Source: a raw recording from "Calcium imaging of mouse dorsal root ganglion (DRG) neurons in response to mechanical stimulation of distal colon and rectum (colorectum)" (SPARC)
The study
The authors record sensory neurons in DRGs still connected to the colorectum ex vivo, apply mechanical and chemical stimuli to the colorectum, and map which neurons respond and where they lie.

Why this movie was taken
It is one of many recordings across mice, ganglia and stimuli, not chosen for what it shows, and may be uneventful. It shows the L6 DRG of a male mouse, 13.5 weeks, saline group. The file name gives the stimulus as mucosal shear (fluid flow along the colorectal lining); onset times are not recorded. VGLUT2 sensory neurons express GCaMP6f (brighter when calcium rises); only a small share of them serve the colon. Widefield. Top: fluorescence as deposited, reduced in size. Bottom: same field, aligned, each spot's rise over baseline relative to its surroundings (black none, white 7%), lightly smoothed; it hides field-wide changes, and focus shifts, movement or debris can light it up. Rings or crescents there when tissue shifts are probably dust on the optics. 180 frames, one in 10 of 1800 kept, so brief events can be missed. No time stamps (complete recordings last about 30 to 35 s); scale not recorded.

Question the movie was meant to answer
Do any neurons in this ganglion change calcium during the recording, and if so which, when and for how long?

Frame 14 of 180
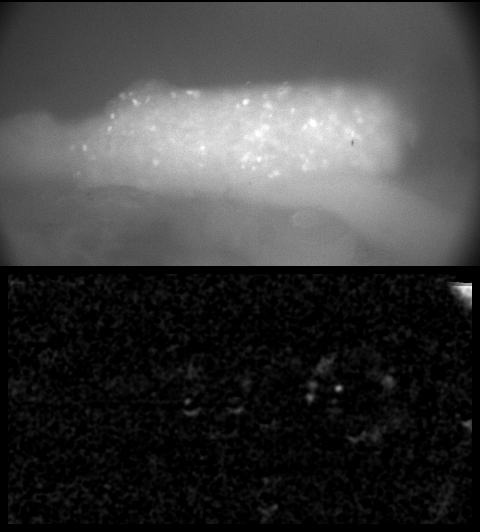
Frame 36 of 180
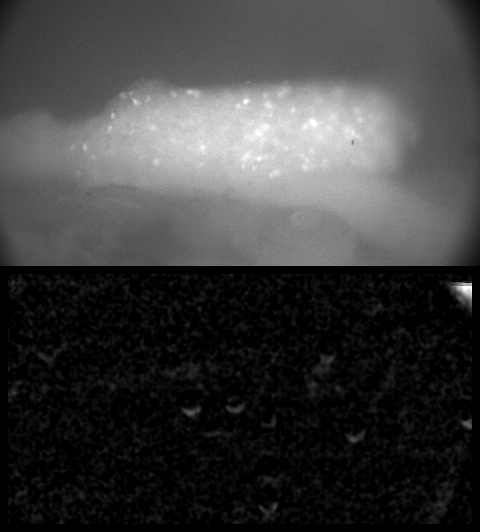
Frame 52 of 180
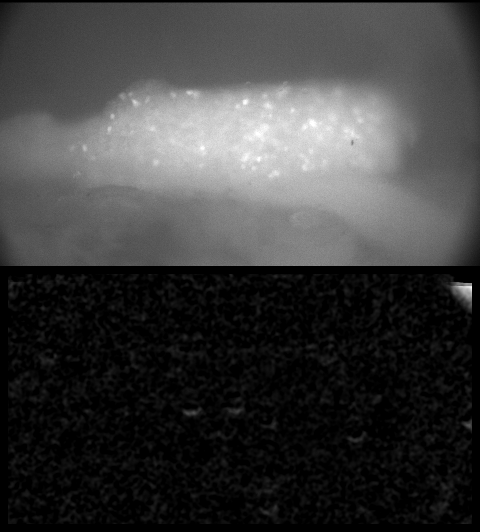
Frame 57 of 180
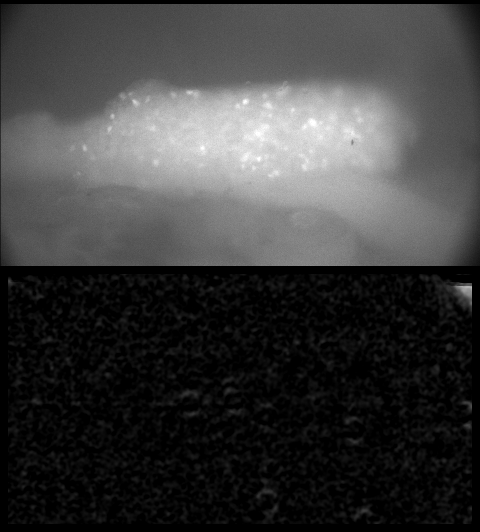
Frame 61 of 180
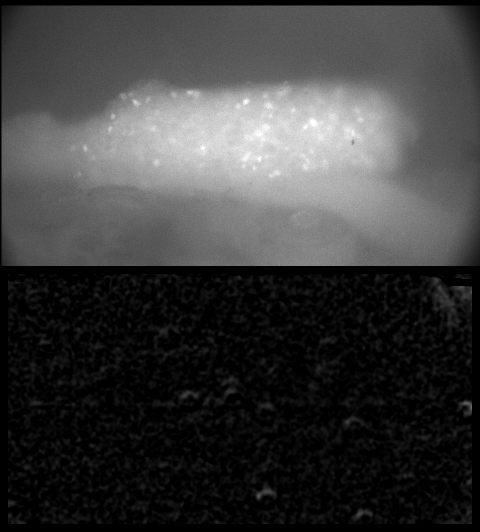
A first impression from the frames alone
Two distant neurons gain and clear calcium together, twice. Frames: both compact spots appear from about frames 10 to 14, are high at 16 to 26 and fade by 36 to 38. Both rise again from about 119 to 121 and are lost by about 148 to 150. At 141 a spot remains just above the tapering-end crescent after the overlying dust patch has thinned, while the stronger cell keeps full brightness. Knowledge: satellite glia and gap junctions couple mainly adjacent DRG somata, so direct coupling over this distance is unlikely. Inference: the two probably share a peripheral drive, such as nearby colorectal endings of similar threshold, and repeated pairing makes chance less likely. The weaker cell lies beside a dust ring, so its time course is less secure.

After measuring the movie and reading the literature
Two distant neurons share episodes, not exact timing
Two nerve cells far apart in one ganglion light up together in all five strong episodes seen in two recordings, but their exact timing varies and one cell once responds alone, which fits two separate sensors sharing one drive rather than one unit.

Three tests that the explanation needs could not be run: stimulus times, proof that these cells serve the gut, and full-rate lags. Cause and mechanism are therefore inferred.

What is seen is solid for one pair in one ganglion. The weaker spot, B, is a real local signal and not dust. Against frames with similar dust displacement, A and B are the two largest rises in the first event (z 49 and 17.5). The second event comes with a tissue step that lights many false spots, but after the tissue returns B stays lit and decays, at z=8 against later frames with dust in the same place. No other pixel away from A and B reaches it, and four other dust discs show nothing comparable.

Both cells take part in 2 of 2 events here, and in 3 of 3 strong episodes of a second recording at the same focus, probably distension. Shifting one trace against the other never reproduces the correlation (0 of 165 in each movie). Exact timing is another matter. Half-rises coincide in the two main-movie events but B leads by 1.6 to 3.6 frames in all three later ones. Ends differ by about two frames in the main movie, in opposite order. In the single weak episode A rises alone: 1.46 against -0.07, with B inside the spread of 203 control spots and far below the 0.45-0.75 that a fixed ratio predicts.

The reader's idea of shared drive rather than direct coupling is favoured. A fixed electrical link, one shared axon or stray light would not let A act alone or let the order vary; a threshold-dependent link is not excluded, since nothing was blocked. 'Similar threshold' and 'nearby endings' remain guesses. My own simpler reading, that A merely has the lower threshold, rests on one episode and does not explain why B often rises first; different adaptation or indicator kinetics may. Two other recordings of this ganglion cannot test B because of focus. Another mouse shows some cells starting together and others apart, judged by eye.

Image processing did not create the pair: the top panel, unsmoothed in time, shows it. Sparse sampling limits timing to about a frame.

The biology is expected. The nearest paper I opened, PMC6513768, mapped 718 colorectal neurons in L6 and found most classes widespread, including one answering both shear and distension; PMC7991386 uses the same classes. Two scattered cells answering one drive follows from that. Only this pair's timing is left, and its figures and derivative traces were unavailable. Full-rate traces with valve times and more pairs would show whether the changing order has meaning.

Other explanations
Dust, movement or focus artefact at B (about 2%). For: B lies in a dust disc's path; event 2 and two lyr1_1 episodes come with tissue steps. Against: shift-matched frames, four dust controls, decay after the tissue returned, the nearly motion-free first lyr1_1 episode.
Chance overlap of independent activity (about 4%). For: only five episodes. Against: 0 of 165 circular shifts in each of 2 movies.
Direct electrical or glial coupling (about 4%). For: shared episodes. Against: distance, A alone once, variable ratio and order. A rectifying or threshold link is not excluded; no blocker was tested.
One axon or shared spike train (about 2%). Against: A alone, variable order, low residual correlation; needs full-rate data.
A central or bath-wide drive rather than gut endings (about 3%): not testable here.
Optical bleed-through (under 1%): 152 px apart, compact spot.

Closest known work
Nearest opened: PMC6513768 (part read): 718 classified L6 colorectal afferents; mucosal, low-threshold muscular and muscular-mucosal somata widespread, high-threshold ones clustered caudally. Same: scattered L6 cells answer the same gut stimuli. Left as new: only the timing of this one pair, in one ganglion.
PMC7991386 (opened, part read): same preparation and classes; same difference.
PMC12140901 (abstract only): clustered firing of adjacent neurons after nerve injury; differs in distance, injury and vascular trigger.
PMC5017920 (Kim 2016, coupled activation; not openable): a lead only.

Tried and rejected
Dust as the source of B: rejected. Chance alignment: tested by circular shifts and disfavoured. 'A has the lower threshold' as a firm claim: narrowed, because it rests on 1 weak episode and B rises first in 3 of 5 strong ones. Shared onset as a general rule: rejected, it holds in 2 of 5. Plateau residuals as evidence of shared spikes: weak and noise-limited. C as a reliable partner: its baseline moves with shift. The lyr2 movies as negative controls: out of focus. D's tail size fit failed and was not used. Processing as the source: alignment and the lower panel's smoothing, background subtraction and clipping can create crescents and soften timing, but the events were remeasured in the unsmoothed, reduced top panel. One-in-ten sampling can hide sub-frame order and single spikes; it cannot create two fixed soma-sized spots. Size reduction and video compression could merge neighbouring cells at either spot; not tested.

